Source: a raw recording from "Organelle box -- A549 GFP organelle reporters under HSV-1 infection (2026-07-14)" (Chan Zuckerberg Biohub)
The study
Live human A549 lung adenocarcinoma cells, each well carrying one GFP-tagged organelle marker, were left uninfected or infected with mCherry-tagged herpes simplex virus 1 (HSV-1) at MOI 3 and imaged on a spinning-disk confocal.

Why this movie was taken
It is one field of a systematic collection pairing organelle reporters with infection; for this marker there are 32 infected fields (wells C2, D2) and 18 uninfected fields (A2, B2). It was not chosen for what it shows and may be uneventful. This field is infected. Top left: GFP-tagged EDC4 (P-bodies) according to the archive, but the name is doubtful: the pattern matches ATG101 (autophagosome formation sites) on other plates, so lines may have been swapped. Top right: label-free phase, one plane. Bottom left: viral mCherry, which fills infected cells, one plane. Bottom right: Hoechst (DNA), one plane. Six frames, at 0, 3, 6, 9, 12 and 15 h after virus addition; 0.351 µm per pixel. GFP is a maximum projection that may not span the whole cell depth. Fluorescence has fixed contrast, gamma 0.7, and may saturate; bleaching, drift and focus are uncorrected. Cells can move, divide or detach unseen between frames.

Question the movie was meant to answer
Do the GFP pattern, cell shape, nuclei and viral mCherry signal change over 15 h after virus addition, and if so, when and in which cells?

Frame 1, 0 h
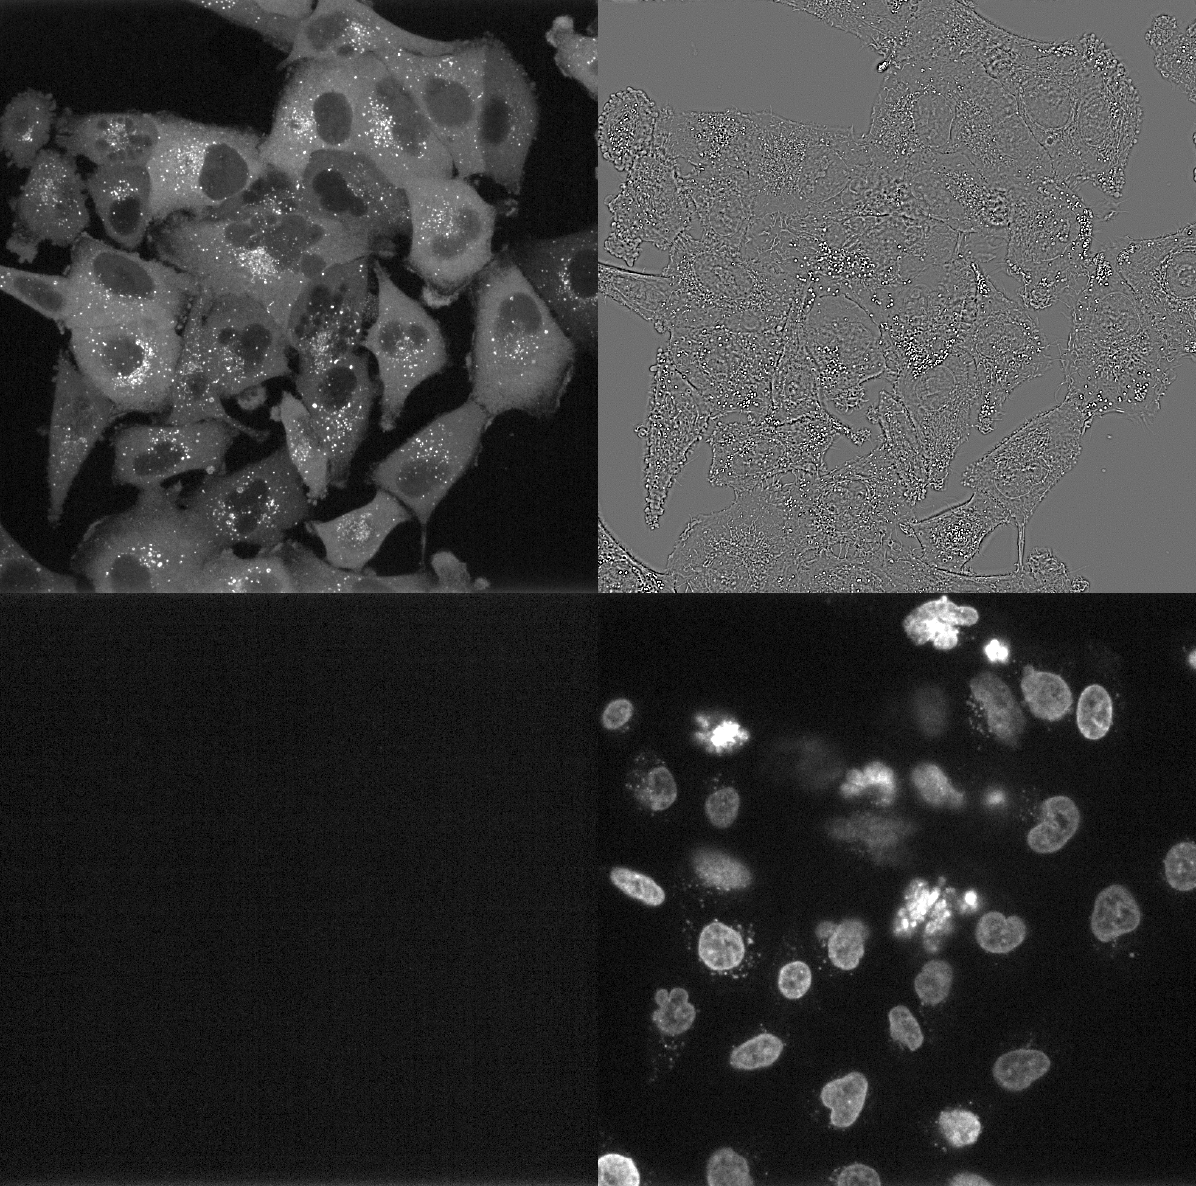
These A549 lung epithelial cells are about to meet HSV-1, which in other work fuses with the cell, sends its capsid along microtubules to a nuclear pore and turns the nucleus into a site of viral transcription and DNA replication. At MOI 3, Poisson statistics predict that about 95% of cells receive an infectious particle. The tagged protein's identity is uncertain, and each candidate asks a different question. EDC4 would report mRNA-decapping P-bodies, relevant because viral vhs degrades mRNA; ATG101, part of the ULK1 complex, would report where autophagosomes start, a pathway HSV-1 restrains through ICP34.5 and Beclin 1.

The cells have not yet made detectable viral mCherry, as expected before viral gene expression. Most are spread and attached, with the GFP protein dispersed through the cytosol, largely kept out of nuclei, and concentrated in many small puncta. These often crowd beside the nucleus, and a few look ring-like, which fits vesicle-associated structures better than scattered P-bodies but does not settle the name.

Several cells already have lobed or fragmented nuclei; some bright, clumped Hoechst masses match clusters of GFP-excluding lobes within spread cells. These abnormalities predate any plausible viral effect, probably reflecting faulty division or prior stress, so later nuclear changes must be judged against them.

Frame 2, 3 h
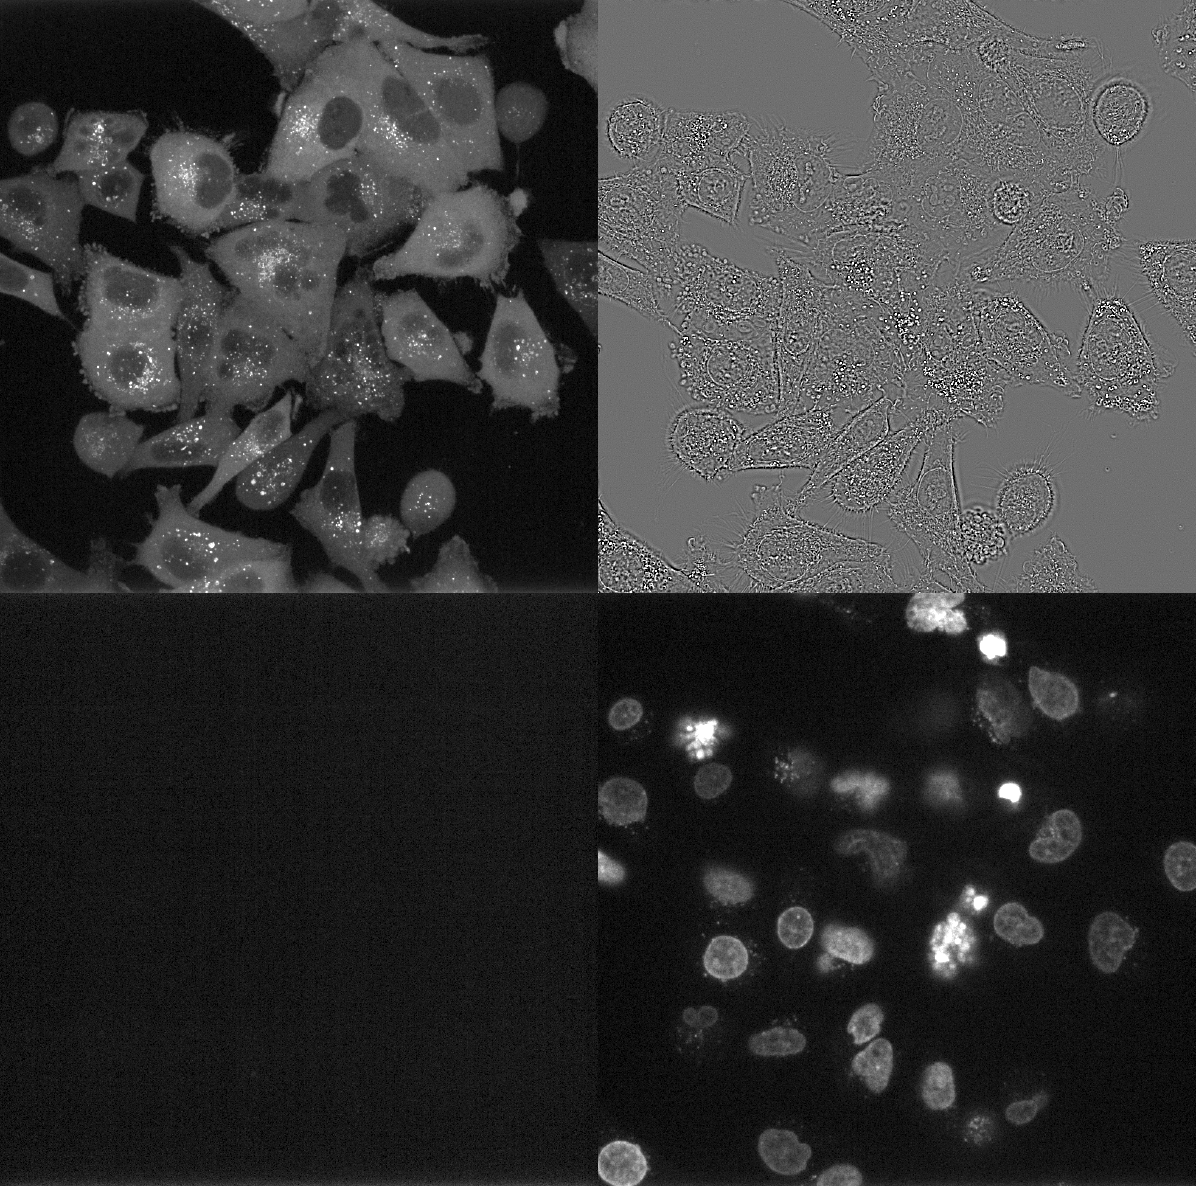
The infected-well cells are losing adhesion or contracting before any viral mCherry is detectable. Cells at the group's margins have gone from spread to spherical, with fine retraction fibres still marking their former footprint, while most neighbours remain attached; cell cover has fallen from about 65% to 57% of the field. In uninfected wells, cover rises over the same 3 h, from about 55–57% to 64–67%, so exposure to the inoculum, not routine imaging, goes with the rounding. Immediate-early proteins could be remodelling actin and adhesion, but a reaction to the inoculum itself is not excluded, and 3 h is earlier than the 8–10 h reported for HSV-1 in HeLa cells (PMC6249643). The rounded cells show no condensed mitotic chromosomes.

GFP puncta persist in most cells, often still beside the nucleus; their modest fall in number also occurs in uninfected wells. One rounded cell has nearly smooth GFP, but others retain puncta, so rounding does not reliably dissolve them. Its faint Hoechst probably reflects a nucleus lifted above the single plane, not DNA loss.

Most in-plane nuclei show no consistent marginated chromatin or enlargement. Two compact, intensely Hoechst-bright masses, present since the start, coincide with small round bodies, probably dead cells or remnants, so not all bright masses belong to spread cells.

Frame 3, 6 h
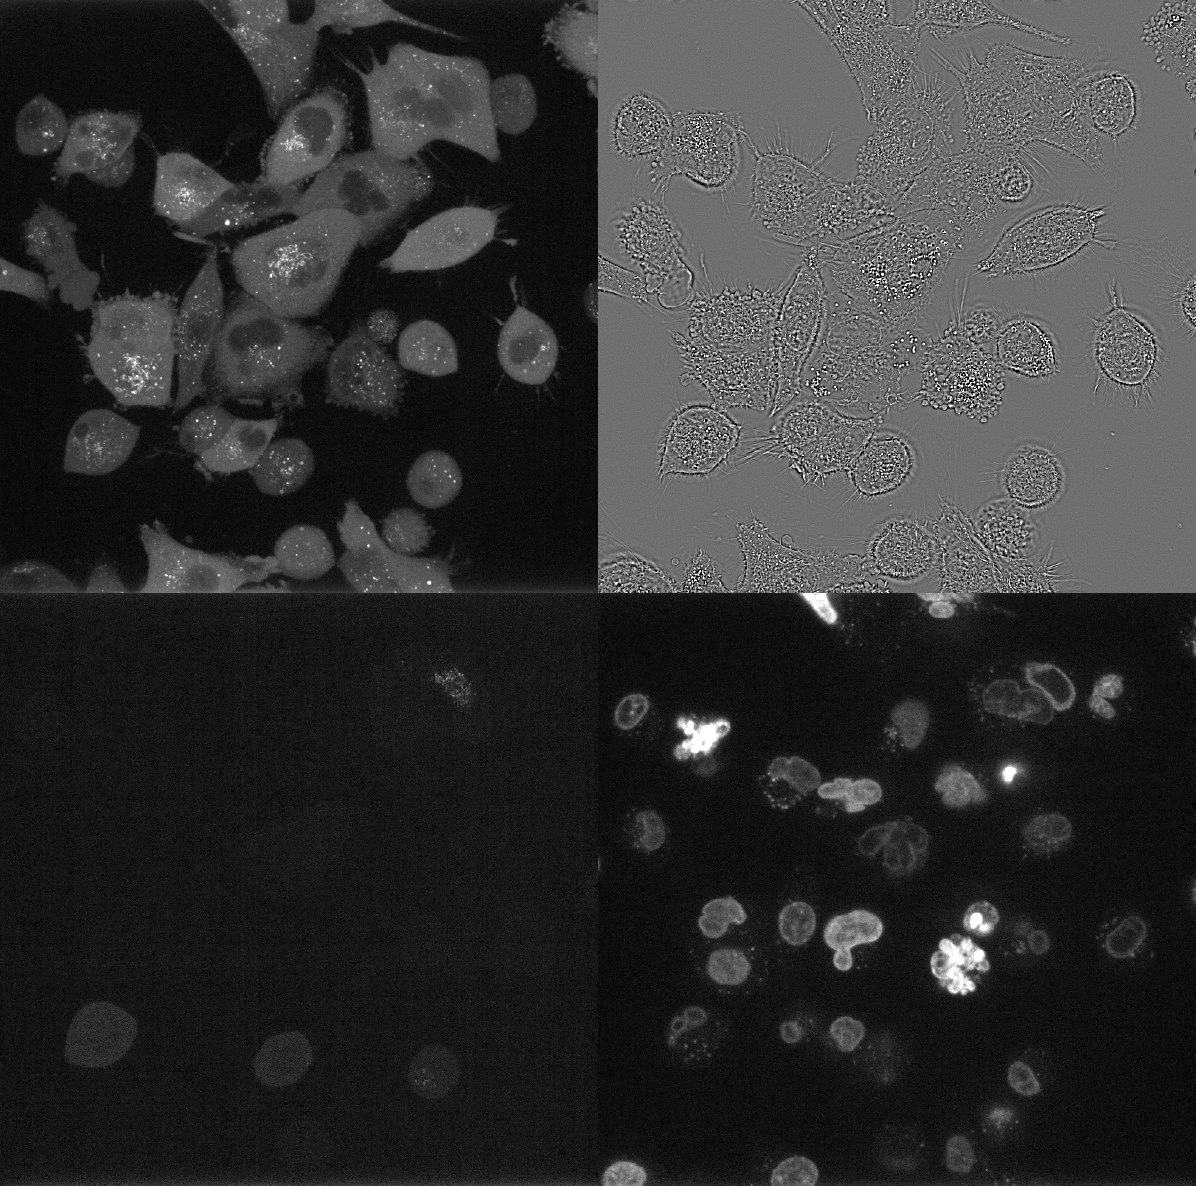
Viral gene expression is now detectable, unevenly, and the group is contracting. Three rounded or retracted cells show faint, diffuse mCherry, one with brighter spots, and a few more, including the large central cell and the round cell at the left margin, are barely above background. In a still-spread cell, granular mCherry overlays a nucleus whose Hoechst has moved from filling it at 3 h to lining its rim. That fits viral compartments displacing chromatin, which in Vero cells begins around 4 h (PMC6832731), though a single plane cannot prove it.

This spread cell has probably fused with its neighbour: the border that separated two cells at 3 h is gone, and faint mCherry fills one outline containing the nuclei of both. HSV-1 glycoproteins gB, gD and gH/gL can fuse cells, although clinical isolates rarely form syncytia (PMC13556964). Overlap of two cells is a weaker alternative.

Many more cells have withdrawn toward spindle or spherical shapes, and cell cover is down to 40% of the field, while uninfected cells keep spreading, to over 70%. Contraction therefore belongs to the infected wells, yet most contracted cells lack mCherry, so it starts before the reporter shows.

GFP puncta persist in mCherry-positive cells. Fewer can be counted across the field, but their density per cell area is unchanged, so crowding in contracted cells could explain it. The nearly smooth rounded cell of 3 h now shows puncta. In two attached cells, perinuclear puncta have become clustered rings and short curved structures, strengthening a membrane-associated identity over P-bodies.

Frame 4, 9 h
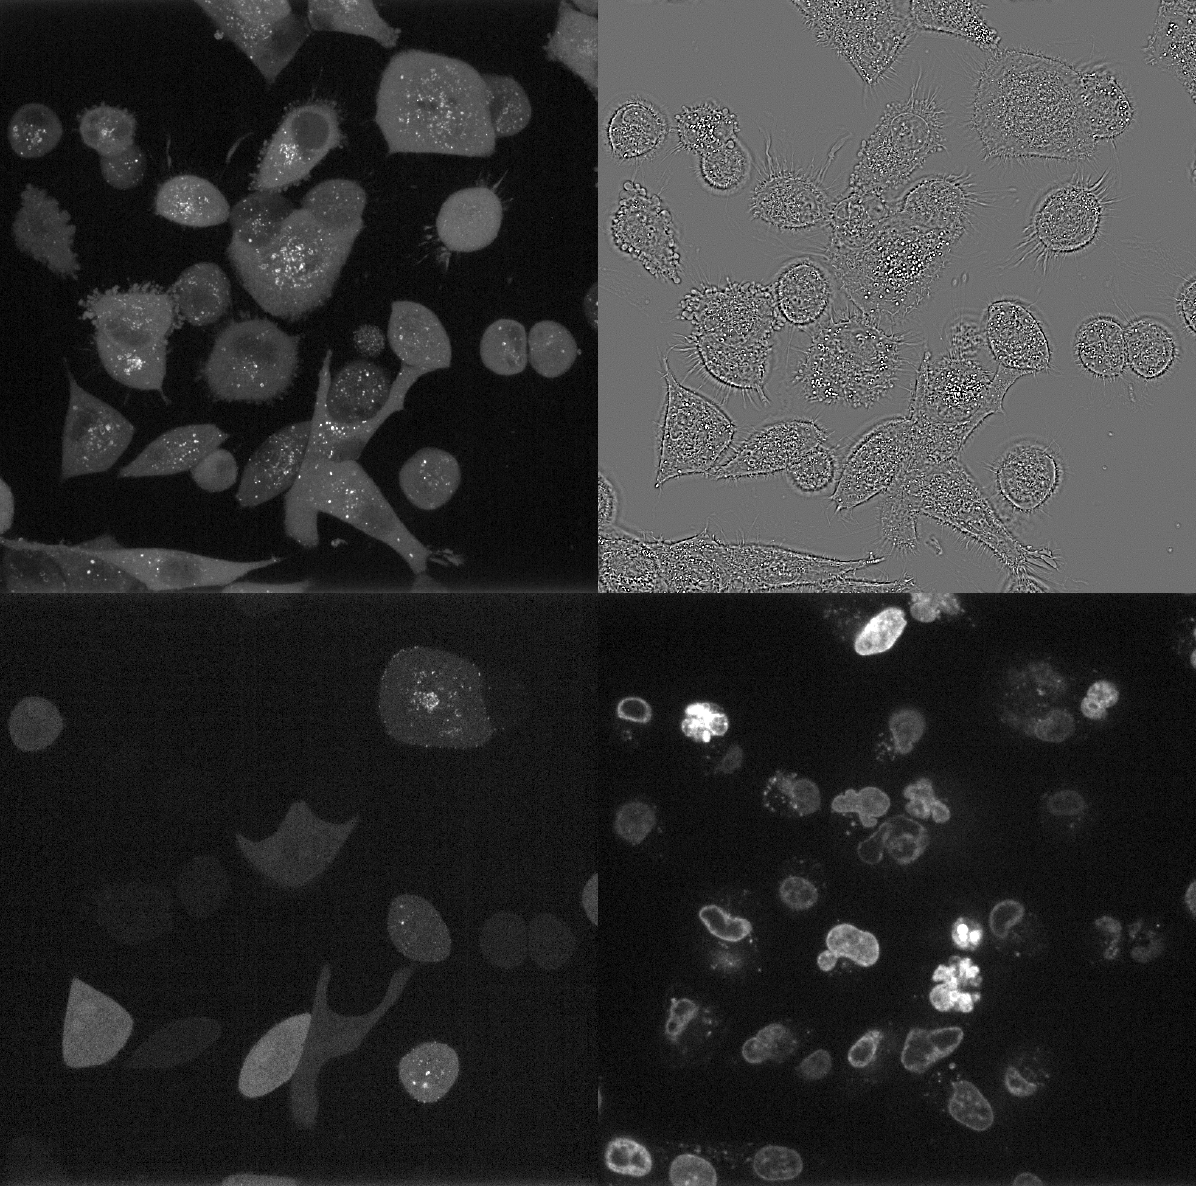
HSV-1 gene expression has spread and intensified, with diffuse mCherry now clear in roughly eight cells and fainter in others, while some touching neighbours remain at background. Such staggering is usual: onset of HSV-1 gene expression can differ between cells by more than 3 h (PMC5671993). Hoechst-rimmed nuclei now largely coincide with mCherry-positive cells. The round cell at the left margin and the large central cell had rimmed nuclei at 6 h when mCherry was barely detectable, so chromatin is displaced before the reporter becomes strong.

In the first cell with granular nuclear mCherry, diffuse signal now fills the whole multinucleate cytoplasm, which supports fusion, with a cluster near faint, mottled Hoechst and scattered peripheral spots. If the tag marks virion components, this could reflect cytoplasmic assembly and egress; its identity is unstated.

On the right, one rounded cell with a single hollow nucleus at 6 h has given way to two touching cells of similar size. They carry equal faint mCherry and together about the same total GFP as the one cell, so it probably divided, although a neighbour moving in unseen is possible.

Infection has not simply driven rounding: two rounded mCherry-positive cells have become triangular and spindle-shaped as their signal rose. GFP puncta and rings persist in strongly positive cells, whereas two cells with little or no mCherry, one rounded and one scalloped, are nearly smooth. Viral expression alone therefore does not predict puncta loss.

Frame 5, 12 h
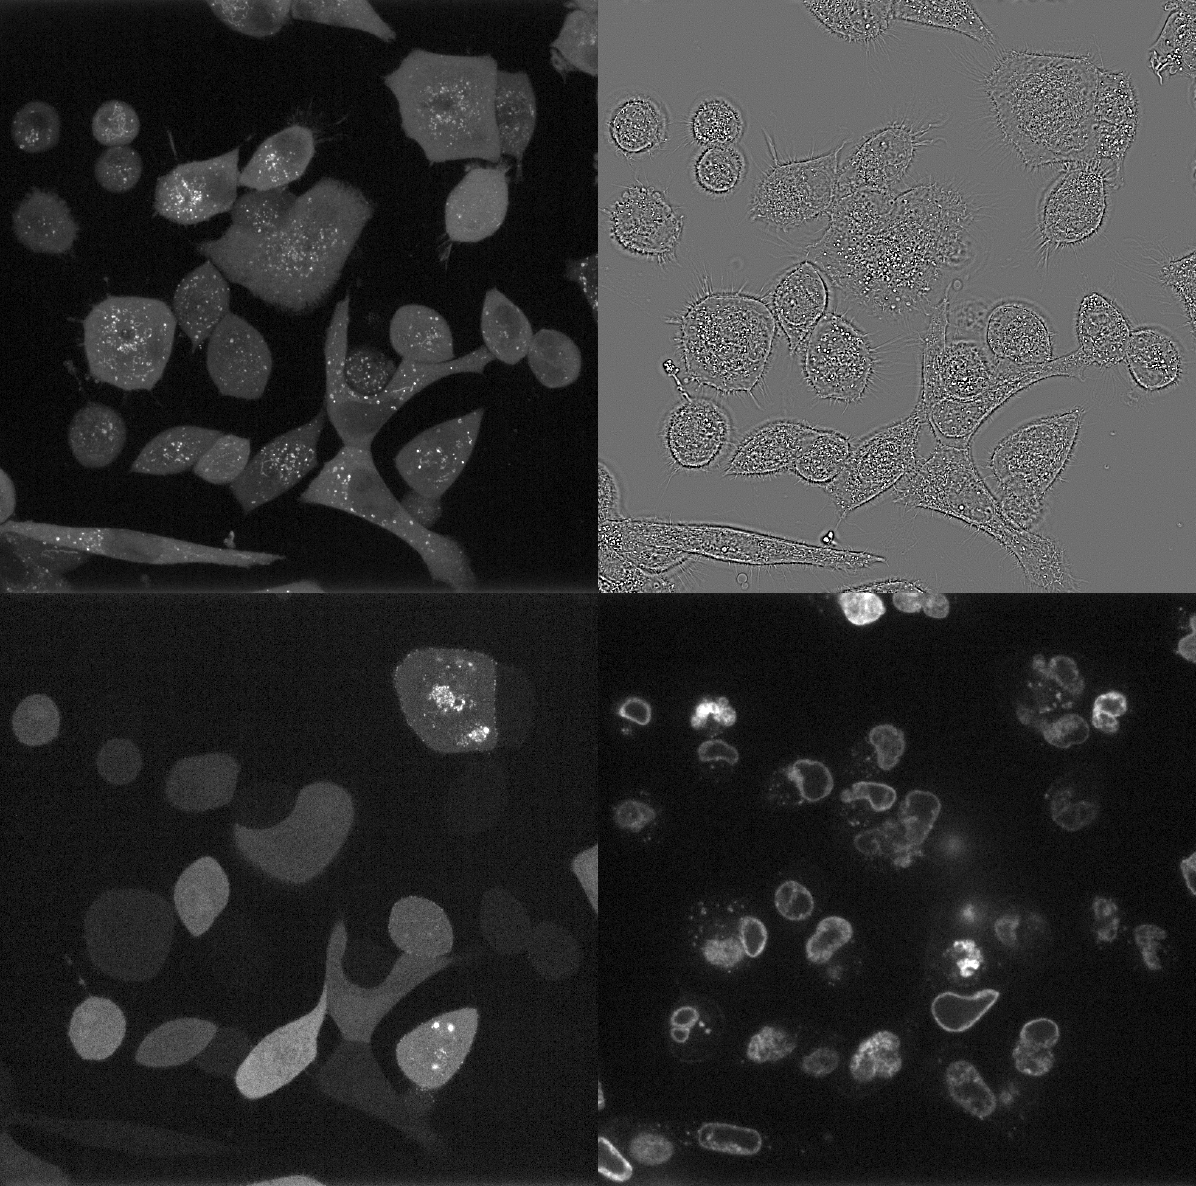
HSV-1 is moving more cells into late-looking infection, but not in step, and the large central cell has probably fused with a neighbour. At 9 h a GFP border separated it from an mCherry-dark cell with evenly stained, lobed chromatin. Now the border is gone, mCherry fills both territories at nearly the same level, and the neighbour's nucleus has become rimmed beside the central cell's lobes. Shared cytoplasm explains the sudden reporter better than independent expression, though that is not excluded; HSV-1 fusion proteins on the cell surface would be the likely cause.

Diffuse mCherry is newly clear in the cell above and to the left of the central one, whose nucleus has changed from evenly stained to hollow and Hoechst-rimmed. The cell indenting the central cell has a newly rimmed nucleus with mCherry only just above background. The spindle cell above has Hoechst gathering at its nuclear edge with no detectable mCherry, suggesting that chromatin displacement can begin before the reporter. Mottled nuclei in some positive cells show that rimming is not universal.

In the first granular cell, mCherry has built up into two large clusters, one overlying a Hoechst-positive region. Another cell has enlarged bright foci over its rimmed nucleus. These probably mark viral assembly sites, if the tag is on a virion component; reporter aggregation remains possible.

Shape stays reversible: several rounded or scalloped cells have spread or become spindle-shaped, while a triangular positive cell has rounded, leaving a beaded fibre. GFP puncta persist in strongly positive cells and have reappeared in the nearly smooth scalloped cell.

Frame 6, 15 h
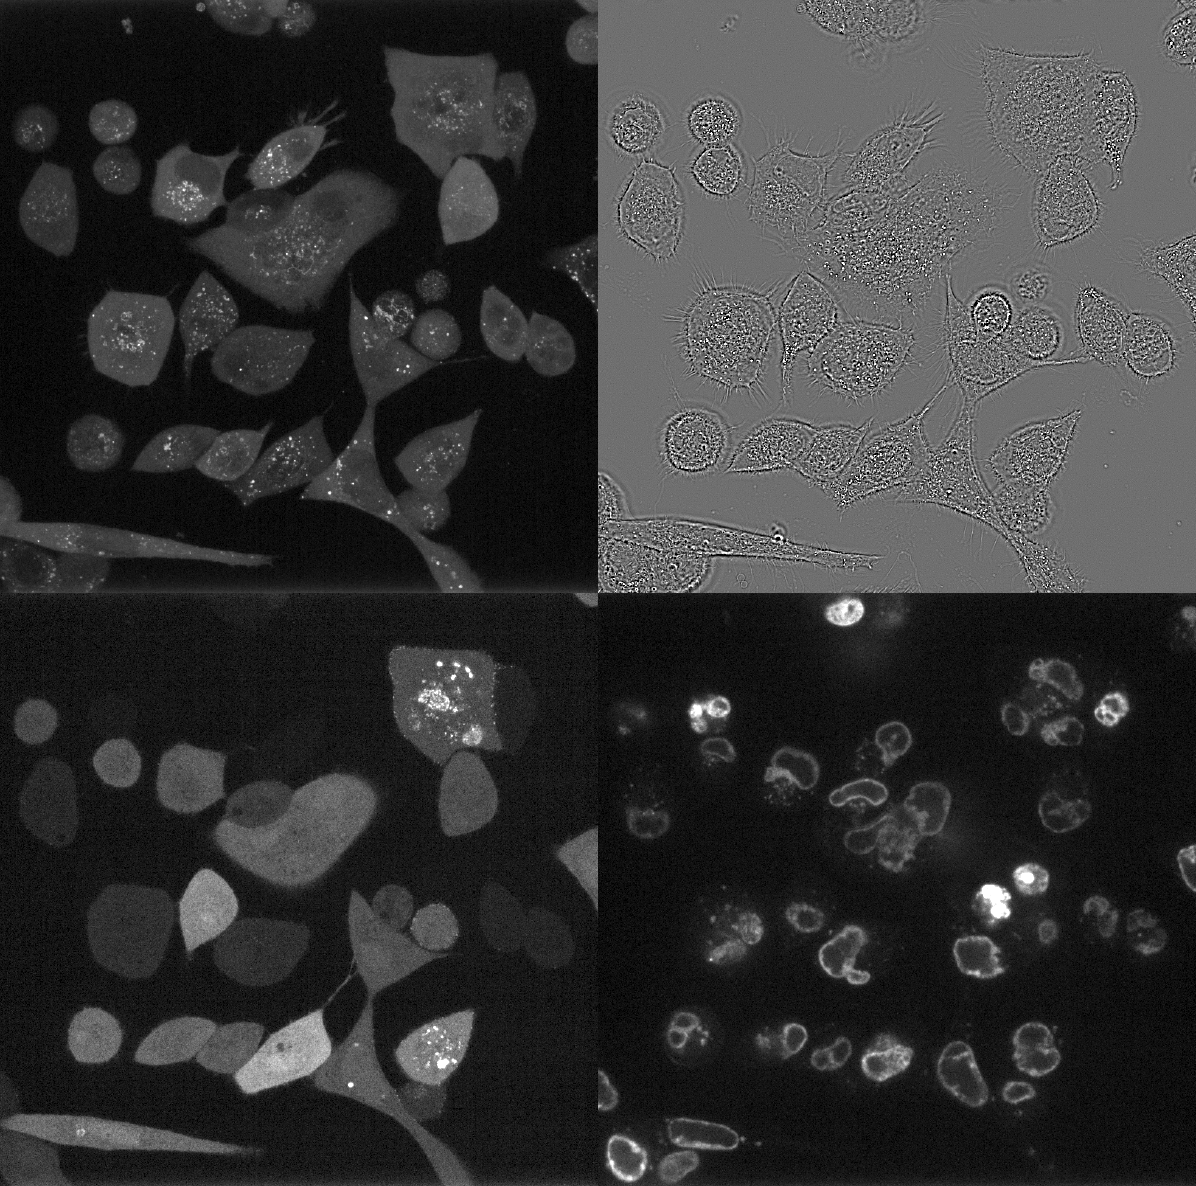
HSV-1 gene expression has reached most cells by 15 h, with mCherry over roughly 90% of the cell area, and rimmed or hollow nuclei are now common. The cell indenting the large central cell and the one below it, barely above background with rimmed nuclei at 12 h, are now clearly positive. The spindle cell above, whose chromatin was already gathering at the nuclear edge without reporter, now has a distinct rim and its first faint mCherry. Chromatin displacement therefore tends to run ahead of strong reporter. The central cell stays uniformly bright across the territory it gained, consistent with a lasting fusion.

In the first granular cell, mCherry foci have multiplied and small spots line its edge; the other focus-bearing cell has gone from a few foci to many. If the tag marks virions, this fits continued assembly and transport to the plasma membrane, but released virus is not demonstrated.

One cell appears to be dying. The cell that carried fragmented, intensely Hoechst-bright chromatin from the start, cradled by a branched neighbour at 12 h, is now a small, phase-dense sphere about 15 µm across with bright compact DNA, tangled GFP structures and rising mCherry. Because its nucleus was abnormal before infection, the virus may not be the only cause. A second small Hoechst-bright body nearby is an older remnant, and a positive round cell beside it has shrunk. There is no widespread lysis.

GFP puncta persist in most positive cells. The nearly smooth cell below the granular one was smooth before turning clearly positive, so smoothness cannot be assigned to late infection.

